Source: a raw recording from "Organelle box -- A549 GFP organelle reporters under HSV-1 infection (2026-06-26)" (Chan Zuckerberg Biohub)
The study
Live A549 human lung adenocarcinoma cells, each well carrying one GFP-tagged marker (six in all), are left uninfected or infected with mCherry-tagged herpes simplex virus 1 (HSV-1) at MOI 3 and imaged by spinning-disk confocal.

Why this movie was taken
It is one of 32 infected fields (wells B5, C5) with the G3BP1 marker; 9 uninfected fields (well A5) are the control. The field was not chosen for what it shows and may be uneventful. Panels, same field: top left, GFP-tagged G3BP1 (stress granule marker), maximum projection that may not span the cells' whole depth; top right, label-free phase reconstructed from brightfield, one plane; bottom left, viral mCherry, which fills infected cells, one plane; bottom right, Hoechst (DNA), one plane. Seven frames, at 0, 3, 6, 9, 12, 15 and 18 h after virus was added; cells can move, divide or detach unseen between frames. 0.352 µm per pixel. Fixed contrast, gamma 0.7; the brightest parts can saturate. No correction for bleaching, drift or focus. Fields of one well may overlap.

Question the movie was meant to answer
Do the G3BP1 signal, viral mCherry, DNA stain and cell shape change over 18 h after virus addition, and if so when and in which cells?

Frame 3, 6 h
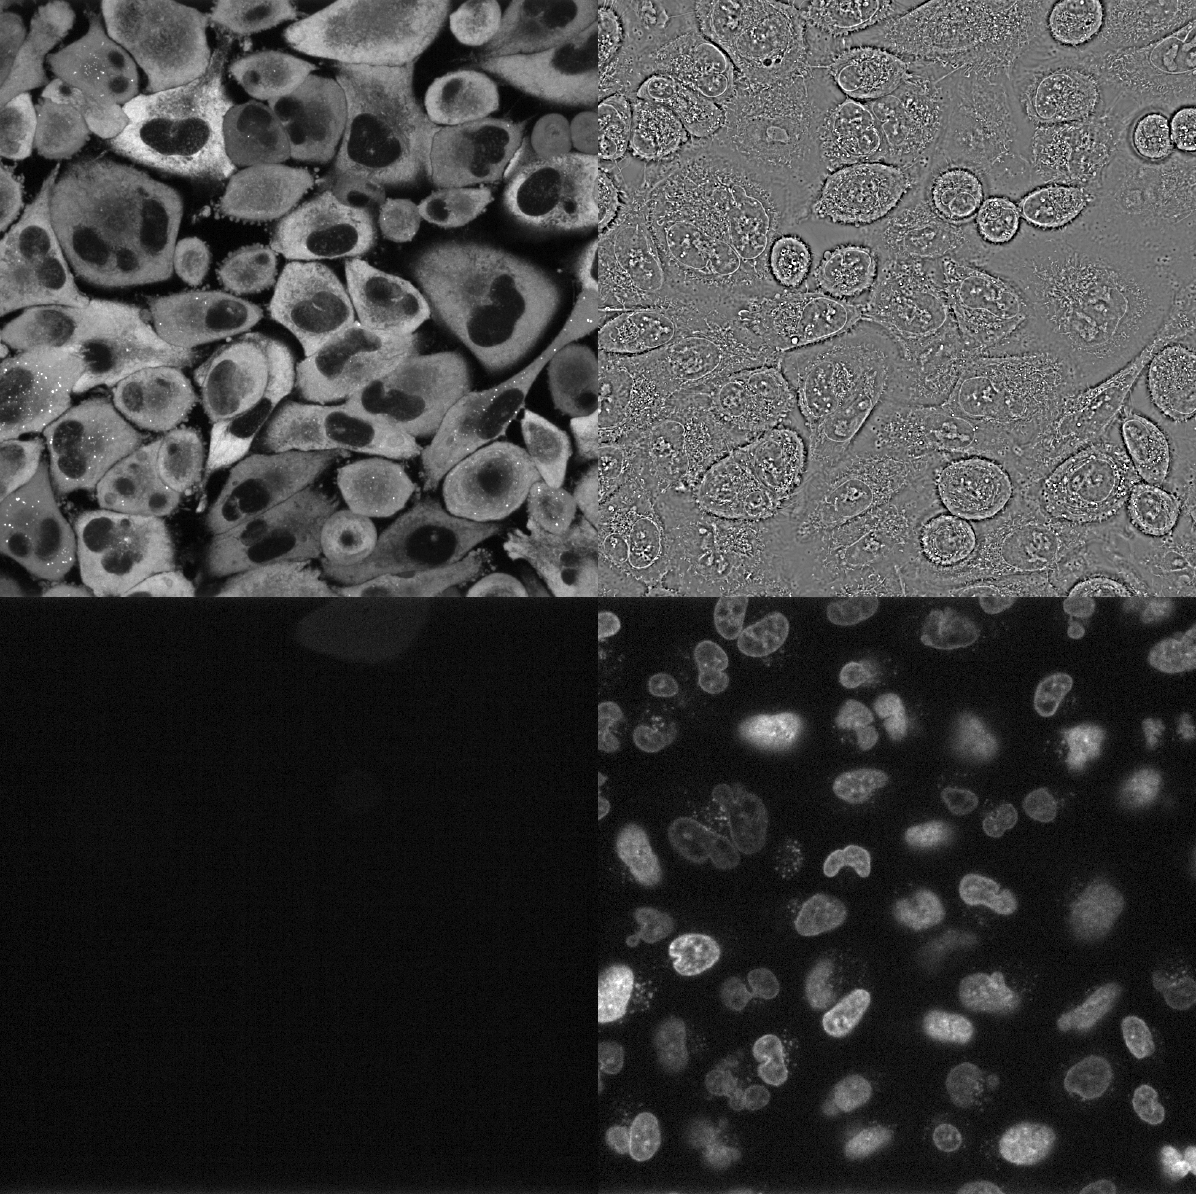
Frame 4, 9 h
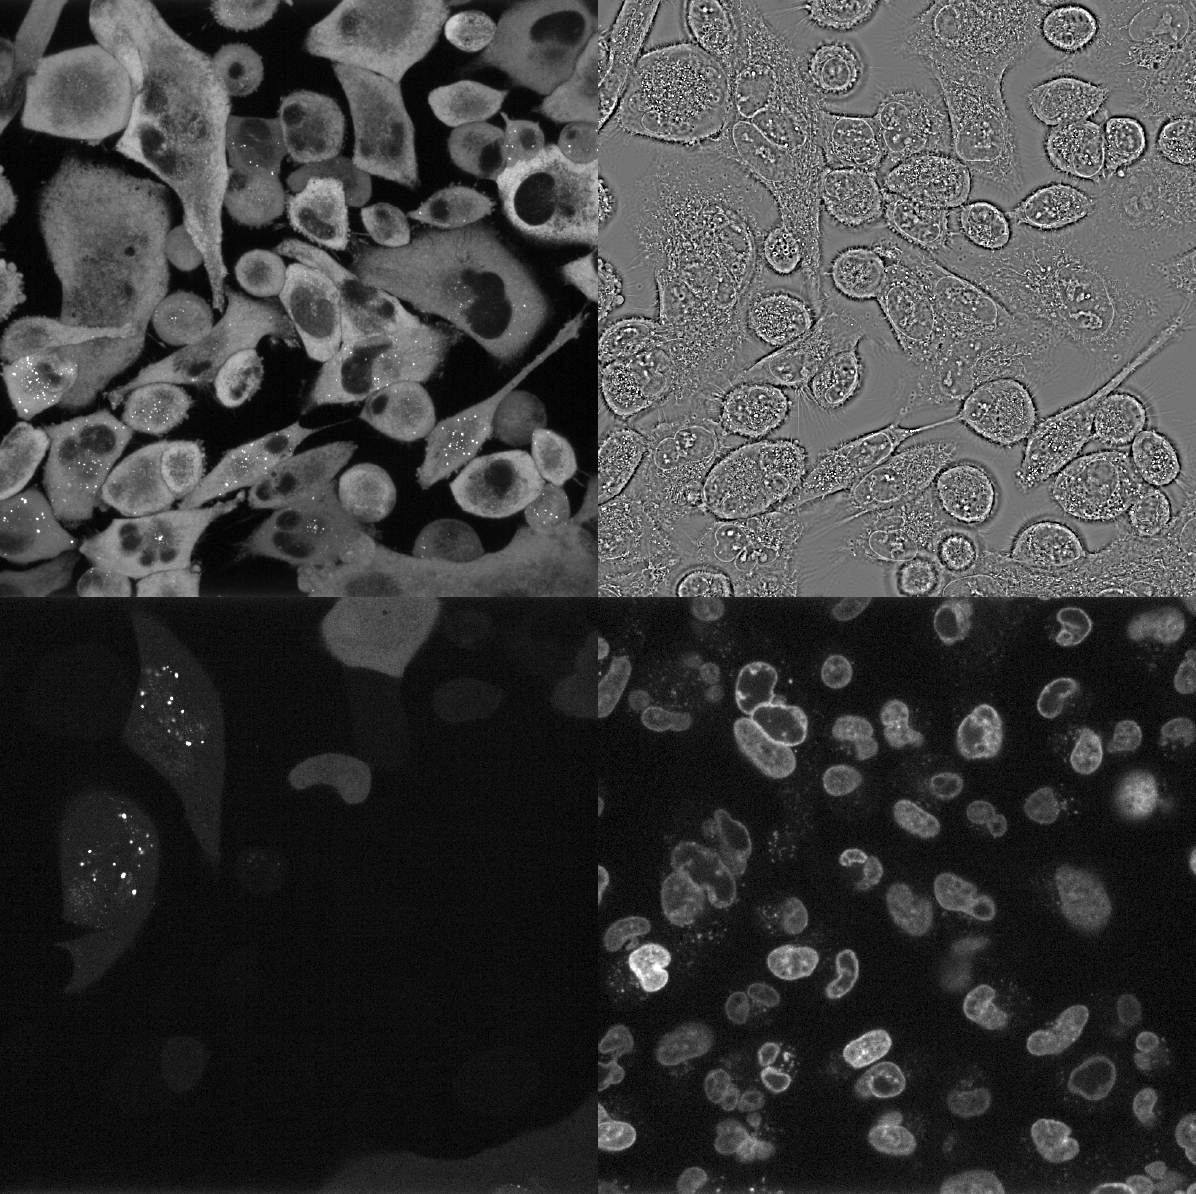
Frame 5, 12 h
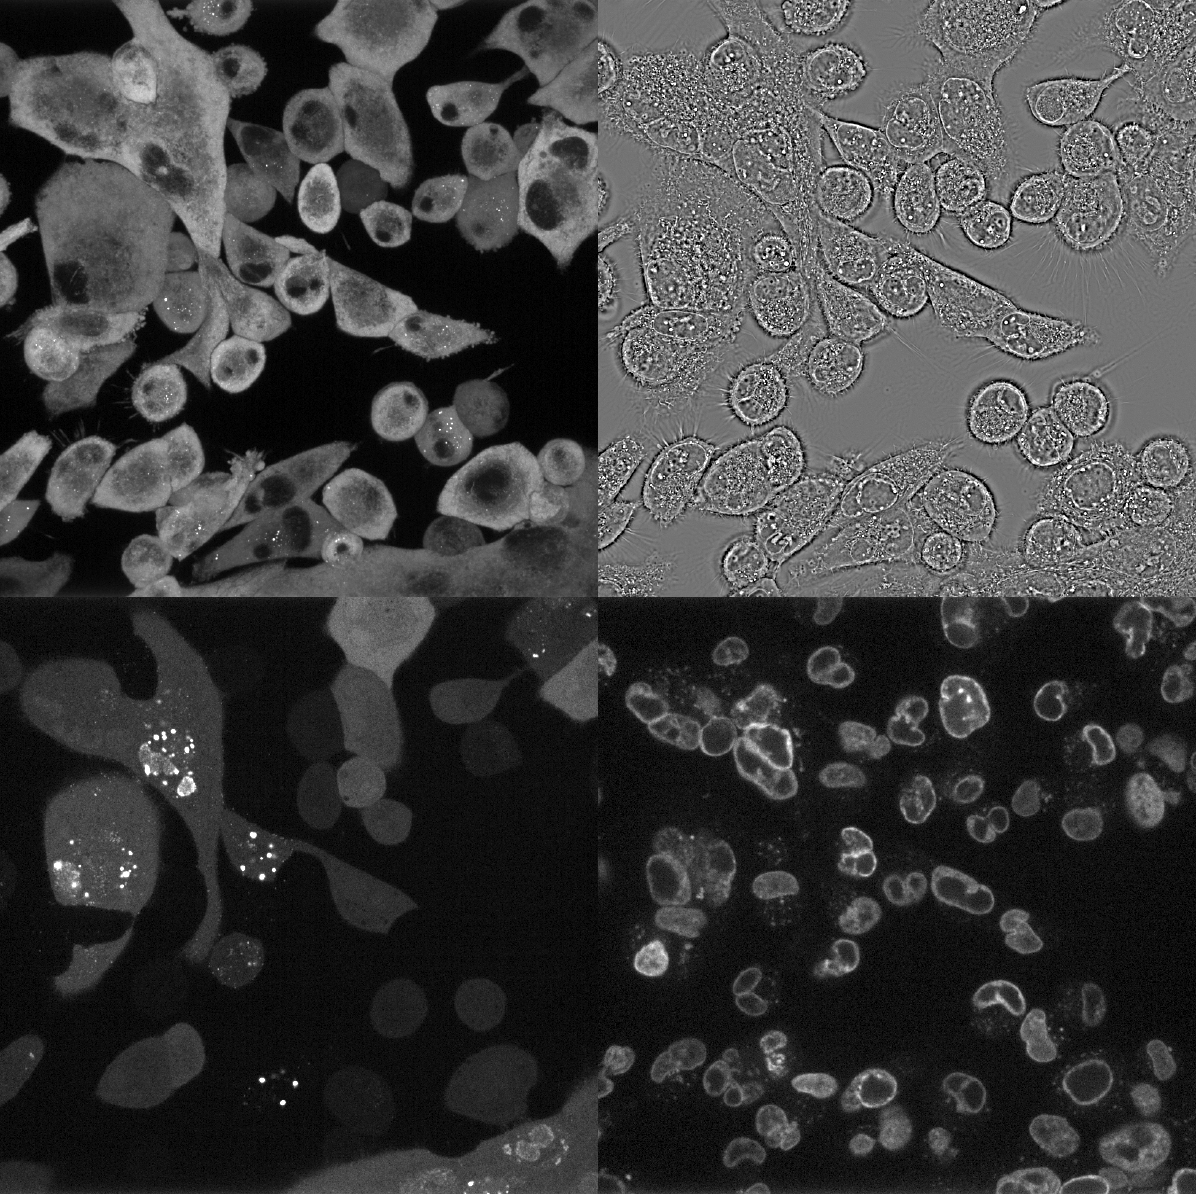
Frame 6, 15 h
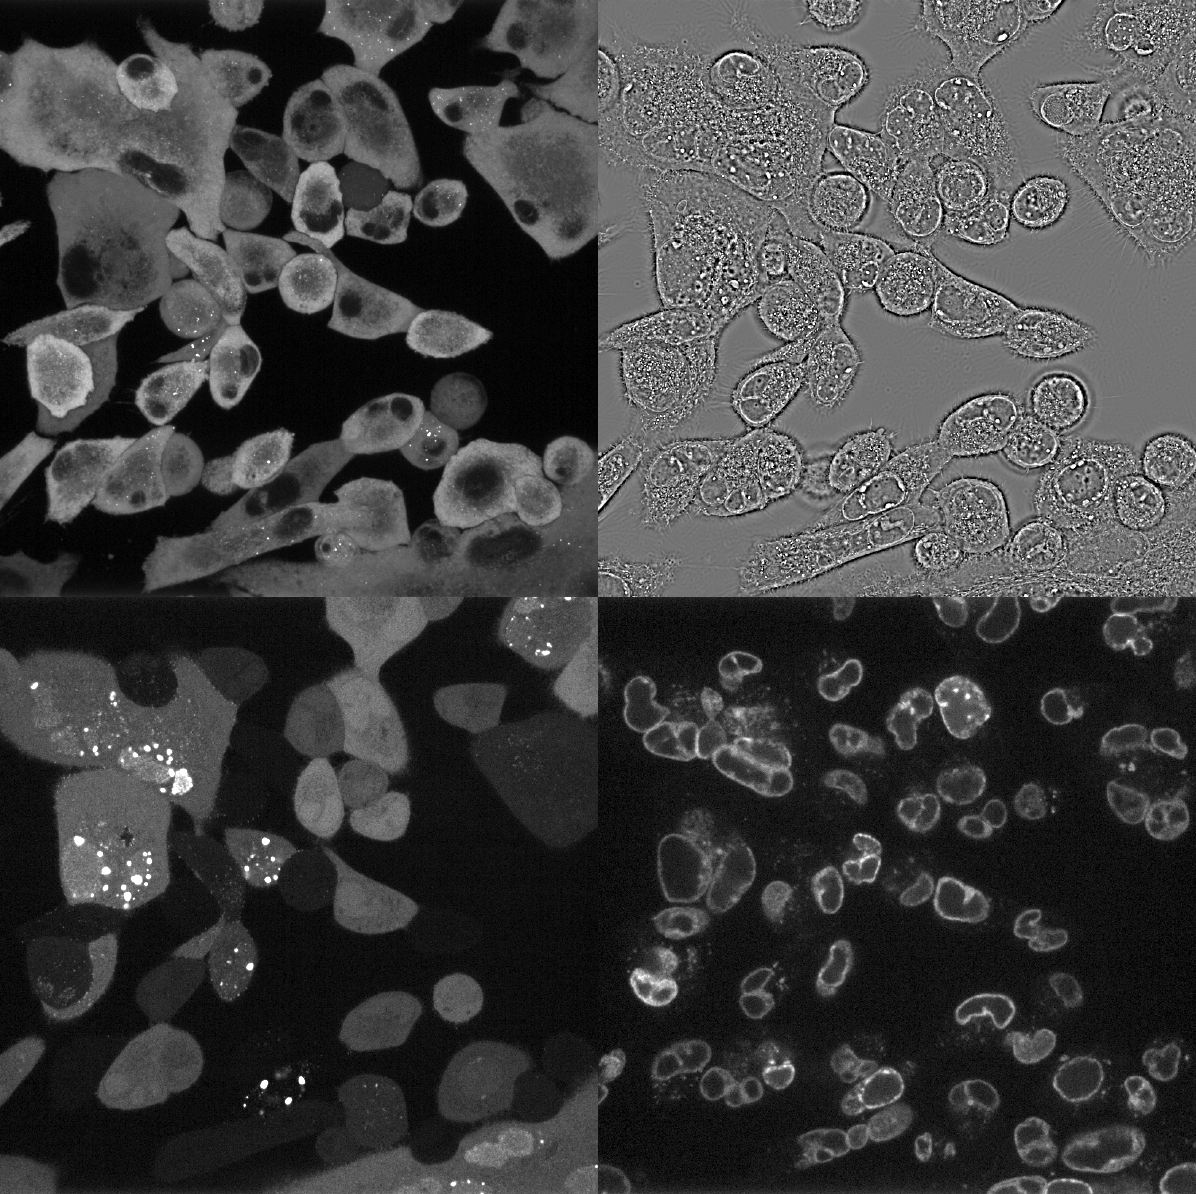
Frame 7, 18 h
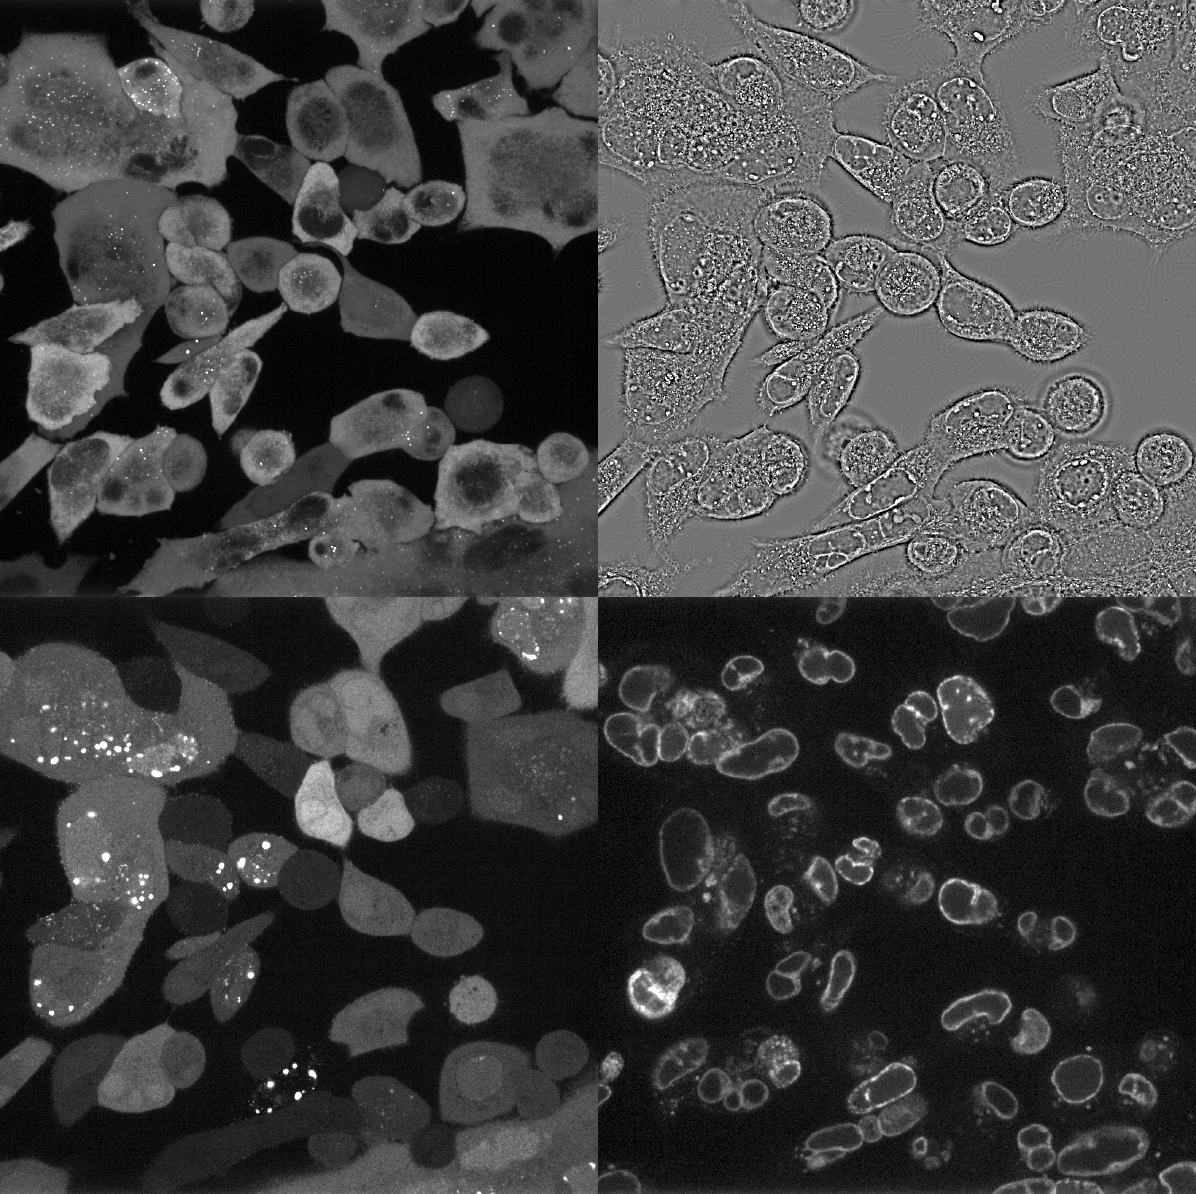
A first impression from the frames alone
G3BP1 condenses in two waves in different cells. Seen: scattered granules appear at 6 h, rise at 9 h mainly in cells without clear mCherry, become fewer at 12-15 h, and return at 18 h, now also as fine specks in strong expressers. Known: HSV-1 proteins blunt PKR signalling and stress granule assembly, and RNase L-dependent bodies also contain G3BP1. Inference: the first wave may be sensing not yet suppressed by virus; the second may be escape from suppression, a different RNA-decay body, or aggregation in failing cells. Other infected fields reportedly show smaller late rises, so strength varies.

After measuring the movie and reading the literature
Stress-granule spots clear as herpes infection advances
In herpes-infected lung cells, G3BP1 spots appeared at 6-9 h, and 5 of 7 spotted cells chosen and followed by hand had clearly lost most of them by 12 h, shortly before the virus's red reporter became visible in them; spots seen again at 18 h varied between fields and were most striking in a few fused or giant red cells.

What counts against the finding comes first. Pooled over four infected fields, reporter-negative area shows no clear dip in spot density (65, 88, 71, 92, 113 per 1e5 pixels at 6-18 h); one field of four, B5_13, has no dip; and two of seven followed granule cells have spots both early and late. Cause and granule identity cannot be tested in this dataset.

The spots themselves are real. In the main field density runs 31, 64, 89, 52, 49, 126 from 3 to 18 h, and a fixed contrast cut keeps the shape. That cut gives a dip then a rise in 3 of 4 infected fields. Two uninfected fields, from one well, are flat from 6 h, though spots are harder to detect there: the 9 h excess is about three-fold after correction. Planted bright spots are recovered increasingly with time (45% at 6 h to 72% at 18 h), which opposes the dip but could account for most of the 6-9 h increase and part of the late one.

At 9 h, reporter-positive area has fewer spots in 4 of 4 fields (0 v 106, 4 v 96, 34 v 85, 13 v 46). This bias is nearly gone by 18 h. The late rise is therefore not special to red cells, although three followed fused or giant cells of the main field did become speckled after turning red. Late specks are fainter, not measurably smaller, and do not match mCherry or Hoechst puncta.

The most useful result is at cell level. Of seven cells with 7 or more spots at 9 h, five in two wells fell to 0-2 by 12 h while mCherry was at background; their mCherry then rose. One kept spots and stayed almost reporter-negative; one cleared only partly. The cells were chosen because they had spots, followed by hand with 3 h gaps, so selection and turnover contribute. The GFP is a maximum projection that may not span the cell: rounding could hide or lose granules, although cell A respread and still lacked them. The reporter is a single plane, so its onset may be seen late.

The likeliest reading is an early stress response that disperses before visible reporter expression, with a separate, variable late condensation. Viral suppression, prior infection of these cells and stress-granule identity are inferences; bystander granules, RNase L bodies and late aggregation remain open.

The record reports no result. The nearest paper opened, PMC13431489, reports GFP-G3BP1 granules rising at 24-36 h in live HSV-1-infected HT1080 cells and varying dynamically. What may be new is only the earlier timing in A549 and the same-cell order in five of seven cells; two vhs papers could not be opened. Unbiased tracking at short intervals, with eIF3 or poly(A) staining, would decide.

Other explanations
1. Detection, projection or lower diffuse GFP. For: sensitivity rises with time, diffuse signal falls about 45%, rounded thick cells hide granules in a maximum projection that may not span the cell. Against: bright-spot sensitivity opposes the dip; cell A has respread by 15-18 h and still has 0-2 spots. Not excluded cell by cell. 0.15 for the dip; 0.4 for much of the weaker late rise and the 6-9 h rise.
2. Change in which cells make up the field (detachment, rounding, moving into the reporter-positive class). For: neither reporter class shows a clear pooled dip. Against: loss inside 5 of 7 followed cells. 0.35 as the main source of the field-level dip.
3. Ordinary asynchronous turnover plus selection of spotted cells. For: selection by eye, 3 h gaps, P and C regain spots. Against: 5 of 7 clear in the same interval. 0.25.
4. Paracrine granules in not-yet-infected neighbours (PMC8976915, a calicivirus). For: spotted cells are reporter-negative. All 5 clearing cells later turn red, which second-round infection would also give. 0.2.
5. RNase L-dependent bodies: no readout. 0.2 early, 0.3 late.
6. Late aggregation in failing fused cells. 0.35.
7. Bleed-through or autofluorescence: no coincidence above chance, though one plane is compared with a projection. 0.05.

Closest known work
NEAREST, passages opened: PMC13431489. Live HT1080 cells with GFP-G3BP1, HSV-1 KOS at MOI 1; stress granules rise at 24 and 36 h, need replicating virus and are PERK-dependent; authors state formation 'varies dynamically' over infection. Same: live GFP-G3BP1 with HSV-1. What is left as new: spots at 6-9 h in A549 and their loss before reporter onset in 5 of 7 same cells, which I did not find in the passages read; its figures could not be seen.
PMC6821131 (passages opened): cites vhs-null HSV triggering PKR and stress granules; no live time course.
PMC12011305 (passages opened): ADAR1 depletion raises PKR activation in HSV-1-infected A549; no G3BP1 imaging in passages read.
PMC8976915 (passages opened): paracrine G3BP1 granules in neighbours of calicivirus-infected cells; different virus.
PMC11998503 (abstract only): pseudorabies IE180 blocks stress granules.
PMC7307175 and PMC11234502 (abstracts only): RNase L and antiviral condensates.
PMC6052315 and PMC4248931 (HSV-1 and HSV-2 vhs and stress granules) could not be opened and may hold closer wild-type time courses.

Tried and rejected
A permissive detector was dominated by cytoplasmic texture and gave high counts in controls; a stricter one was checked by overlay. A script that returned nothing was split and rerun. Rejected: falling sensitivity to bright spots as cause of the dip; bleed-through. Narrowed on review: 'two waves in different cells' (2 of 7 followed cells carry both), 'late specks mainly in strong expressers' (per-area density favours negative area in 2 of 4 fields), 'fine' specks (same measured area). Needed but not run: tracking every cell, cell-level statistics, counting granule cells lost by detachment, cell-matched planted spots, planting at 3 h, the other 28 infected fields. Cannot be run here: staining, mutants, knockouts, raw z-stacks, shorter intervals.

